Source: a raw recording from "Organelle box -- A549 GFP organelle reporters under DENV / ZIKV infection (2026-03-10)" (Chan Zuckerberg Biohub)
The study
Live A549 human lung adenocarcinoma cells, each well carrying one GFP-tagged organelle marker, were imaged in 3D every 6 hours on a spinning-disk confocal in two uninfected wells, one Dengue-infected well and one Zika-infected well per marker.

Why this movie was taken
It is one field of uninfected control well B3, a comparison for the infected wells; nobody chose it for what it shows. Left panel: GFP-tagged ACTB, a marker for the actin cytoskeleton, as the archive's maximum projection, which may not span the cells' whole depth. Right panel: label-free phase of the same field, one plane, reconstructed from brightfield. Scale 0.353 µm per pixel. There are only 4 frames, at 0, 6, 12 and 18 h after the first, so cells can move, divide or detach unseen between them. Fluorescence is reduced in size and shown at fixed contrast with gamma 0.7; the brightest parts can saturate. Bleaching, drift and focus are not corrected. No channel labels nuclei, membranes or virus. Fields of one well may overlap and are not independent replicates.

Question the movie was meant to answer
How do the GFP-ACTB signal, cell shape and cell number look over 18 h without virus, as a baseline for infected wells?

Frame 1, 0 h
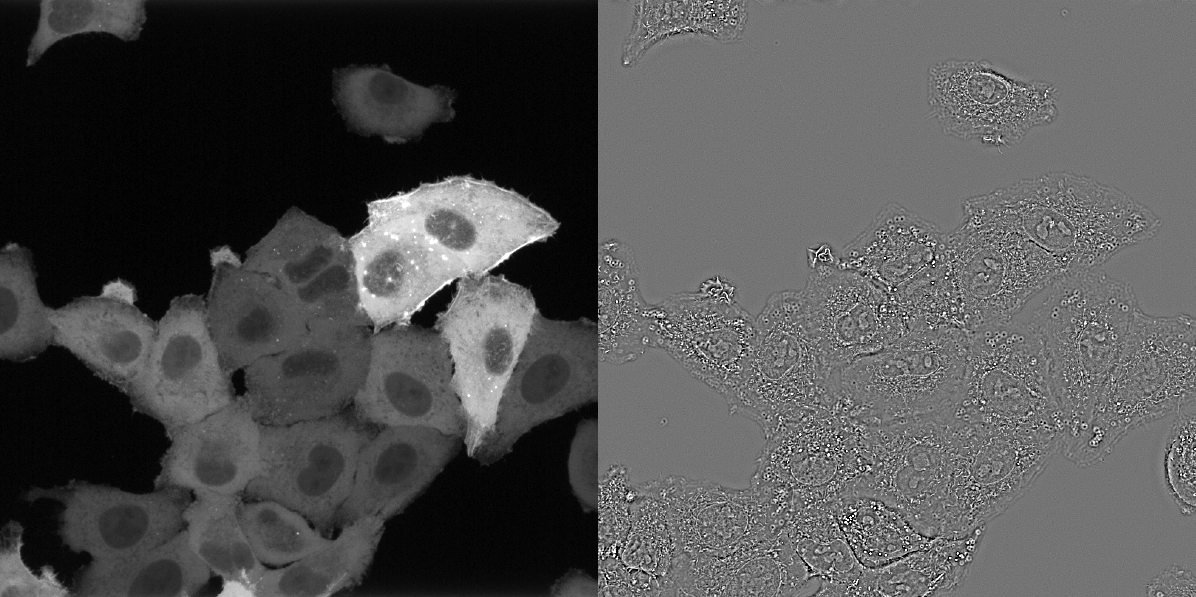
These A549 cells, an epithelial line from lung adenocarcinoma, shape themselves with actin, which cycles between soluble monomers and filaments. In migrating epithelial cells generally, filament growth pushes the front out as lamellipodia and filopodia, while myosin pulls on bundles to tension edges and retract the rear. GFP-ACTB reports both pools, so its brightness reflects how much tagged actin a cell carries as well as how much is polymerised. Flaviviruses are known to engage and rearrange the host cytoskeleton (PMC4546964); this uninfected well shows what shape, signal and cell number do without virus.

At the start the cells form a spread, cohesive island with free space around it and a few cells apart. Most carry a diffuse cytoplasmic signal, probably largely monomer, with darker nuclei where tagged actin is scarcer. Expression varies widely: the brightest cells, at the island's margin, show thin spikes and a smooth, concave bundled edge facing a gap, which suggests contractile tension. Their bright puncta could be actin patches or aggregates of overexpressed protein. Some dimmer cells fold small actin-dense ruffles outward at the free edge. Two nuclei share the brightest area with no clear border between them, so they could be neighbours, recent daughters or a binucleate cell. Two elongated nuclei lie side by side in a dimmer neighbour, and phase shows a sharp straight line between them, so they are probably two cells, perhaps recent daughters. Phase shows mostly flat, granular cells with intact nuclei; one cell cut off by the field's edge is thicker but still has a nucleus, so none is clearly in mitosis.

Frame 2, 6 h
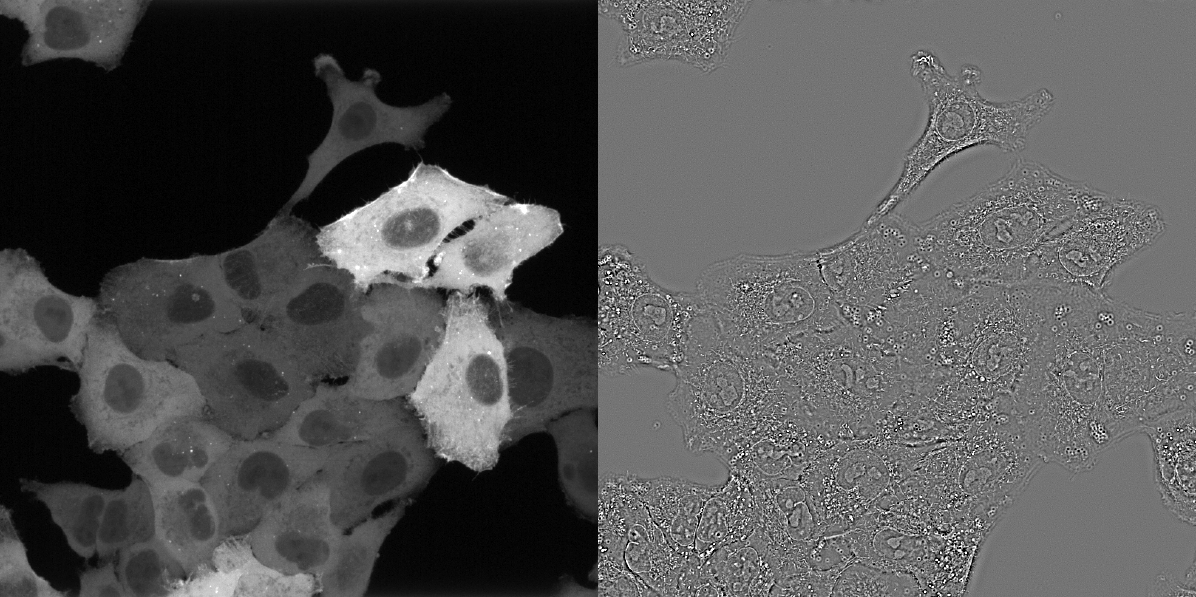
The island's cells are rearranging while largely keeping contact, as actin protrusion and myosin tension probably shift between their edges, and at least one has probably divided unseen. Near the lower left margin, a dim cell with one round nucleus has given way to two narrow nuclei side by side in equally dim cytoplasm; phase shows a line between them, which fits newly formed daughters. The brightest area now splits into two cells with one nucleus each, so it was not a binucleate cell at this point. Thin strands of GFP-ACTB span the clefts between them, probably retraction fibres or remaining adhesions under tension; their similar brightness fits sisters but does not prove it. Their bright puncta are fewer, which could mean turnover or a different depth in focus. The paired nuclei of the dimmer neighbour have probably moved apart, as separate cells can.

Just below the bright pair, the bright elongated cell has replaced its narrow lower tail with a broad, spiky margin, suggesting its protrusive end has switched. The isolated cell, probably the same one, has become branched, with a long process reaching the island. Phase shows intact, spread cells, so uninfected A549 cells can change this much in 6 h.

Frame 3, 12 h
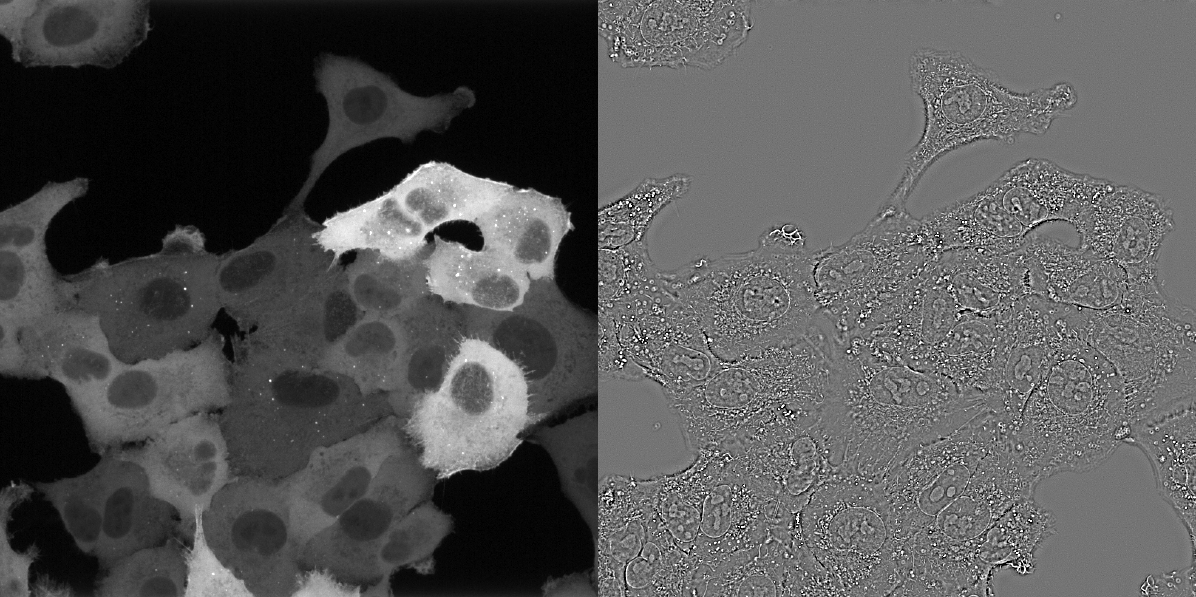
The uninfected cells are probably proliferating: the two brightest cells, with one nucleus each at 6 h, have given way to a similarly bright group with four smaller nuclei. The simplest reading is that both have gone through nuclear division unseen, and such close timing would fit sisters, though it does not prove it. On one side, two closely apposed nuclei share cytoplasm without a clear border, so division there may be incomplete or have left a binucleate cell. The other two nuclei lie in lobes curving around a new gap, its smooth edge probably under myosin tension; this side is about a quarter dimmer, from lower expression or thinner cytoplasm. Their puncta have partly returned. Below the group, a moderately bright cell has also been replaced by two, each with one nucleus and nearly its brightness, and phase shows a border between them, so cytokinesis there has probably finished.

The bright cell below has withdrawn its upper end and become broad and rounded in outline, with spikes along its flank; its intact nucleus and spread body argue against mitotic rounding. The isolated cell has widened its branched front but keeps its tether to the island, while a cell at the left edge has extended a process into free space.

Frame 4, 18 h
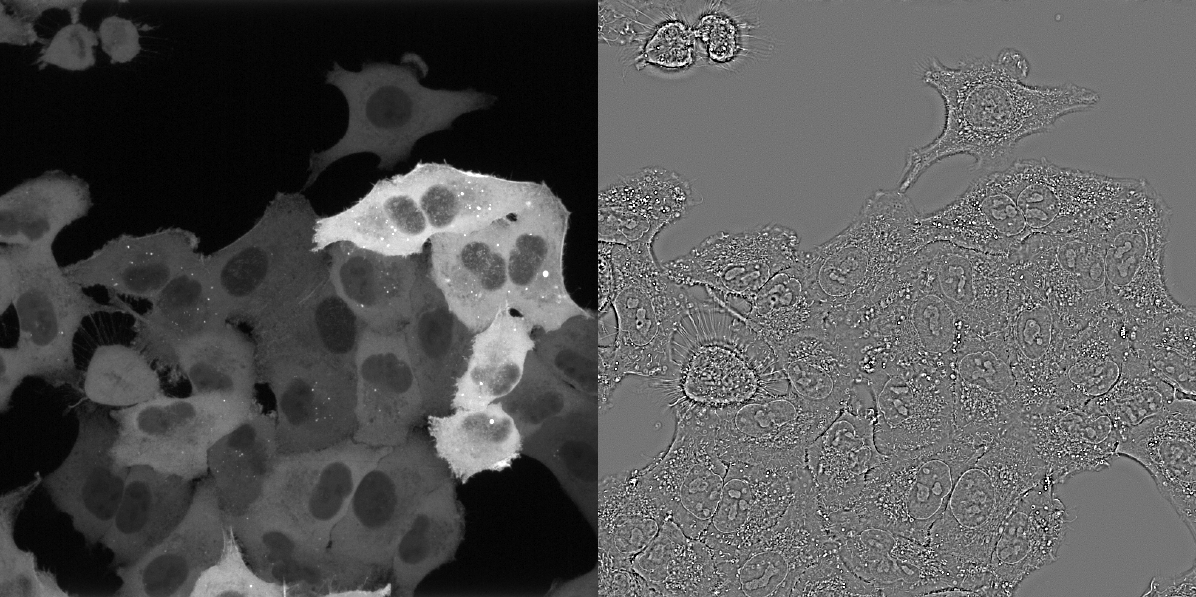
The uninfected cells are still proliferating, and mitosis is now visible. At the island's left side, one cell has rounded up on radiating retraction fibres, which hold mitotic cells to the substrate and guide daughters as they respread (PMC7614879). It shows no rounded nucleus in either channel, only a faint, narrow band where tagged actin is scarcer, consistent with condensed chromosomes seen edge-on, perhaps a metaphase plate. At the upper left, two small rounded cells with similar fibres have replaced a large spread cell. Phase shows a short bridge still joining them, and one has a clear dark band rather than a round nucleus, so they are probably daughters finishing cytokinesis. Two other cells have probably divided and already respread: the bright cell below the group has become two similarly bright, smaller cells with a narrow contact, and a dim cell with puncta at the island's upper left margin has become two dim, punctate cells with a border between their nuclei.

The brightest group has nearly closed its gap. A sharp step in brightness separates its two nuclear pairs, but within each pair the nuclei lie close together in apparently shared cytoplasm with no clear border, so failed cytokinesis may have left two binucleate cells. Unresolved borders remain possible, and excess tagged actin could contribute. The isolated cell has shortened its tether. Rounding and altered actin shape thus occur without virus.

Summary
A549 cells cycle actin between monomers and filaments. In epithelial cells generally, filament growth extends edges, while myosin tension retracts rears and reshapes the cell for division. At 0 h these uninfected cells form a cohesive island with free space around it, and GFP-ACTB is mostly diffuse, with spikes, ruffles and bundled edges at the margins. By 6 h the two nuclei in the brightest area belong to two cells joined by thin strands, a bright cell below has exchanged its tail for a spiky front, the isolated cell has branched and reached the island, and a dim cell at the lower left has probably divided. By 12 h the two brightest cells have given way to four nuclei, so both probably completed nuclear division unseen, and a moderately bright neighbour has probably become two cells. By 18 h the bright cell below and a dim punctate cell at the island's margin have probably divided too. One cell at the island's left has rounded on radiating fibres, probably in mitosis, and two small rounded cells at the upper left, still bridged, are probably daughters finishing cytokinesis. The island stays connected while its cells exchange positions and shapes.

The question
The movie answers this partly. GFP-ACTB stays mostly diffuse and varies widely between cells in all four frames. The median signal within cells stays within about 10% of its starting value, though saturation and uncorrected bleaching limit that reading. Cells mostly remain flat and attached, but shape changes strongly within 6 h (0 to 6 h), and clear mitotic rounding appears at 18 h. Clearly visible nuclei rise from about 23 to 25, 28 and 36 by eye, and cells cover about 49% of the field at 0 h and 63% at 18 h; the probable divisions in every interval support growth, though cells also enter and leave the field. Cells crossing the field's edges, lobed nuclei, unclear borders and possible binucleate cells make the cell count approximate. One field cannot give the normal range, but rounded or dividing cells also appear in two other uninfected fields, one of them from another well, so rounding or altered actin alone should not be read as infection.

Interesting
1. The brightest group ends with two pairs of closely apposed nuclei in apparently shared cytoplasm (18 h; one pair already at 12 h). Cytokinesis may have failed in both, perhaps because of excess tagged actin; confidence is low. Against this, the bright cell below split into two, and dimmer paired nuclei show a border in phase that GFP-ACTB hardly reveals. Membrane and DNA labels with imaging every few minutes would test this, as would comparing binucleation across expression levels.

2. Brightness seems to pass to daughters: the pair of bright cells at 18 h, and the dimmer pairs at 6, 12 and 18 h, carry signals close to their likely parents'. Stable expression differences between lineages could explain this, with moderate confidence. The right-hand side of the brightest group is already about a quarter dimmer than its neighbour at 12 h and stays dimmer at 18 h, perhaps because it is thinner. Lineage tracking with volume-corrected 3D intensity would separate these.

3. The isolated cell attaches to the island by 6 h and keeps a tether that is shorter at 18 h. It could be pulling itself back through a cell contact or trailing a stuck rear; confidence is low. Labelled E-cadherin and paxillin, with myosin inhibition, could distinguish them.

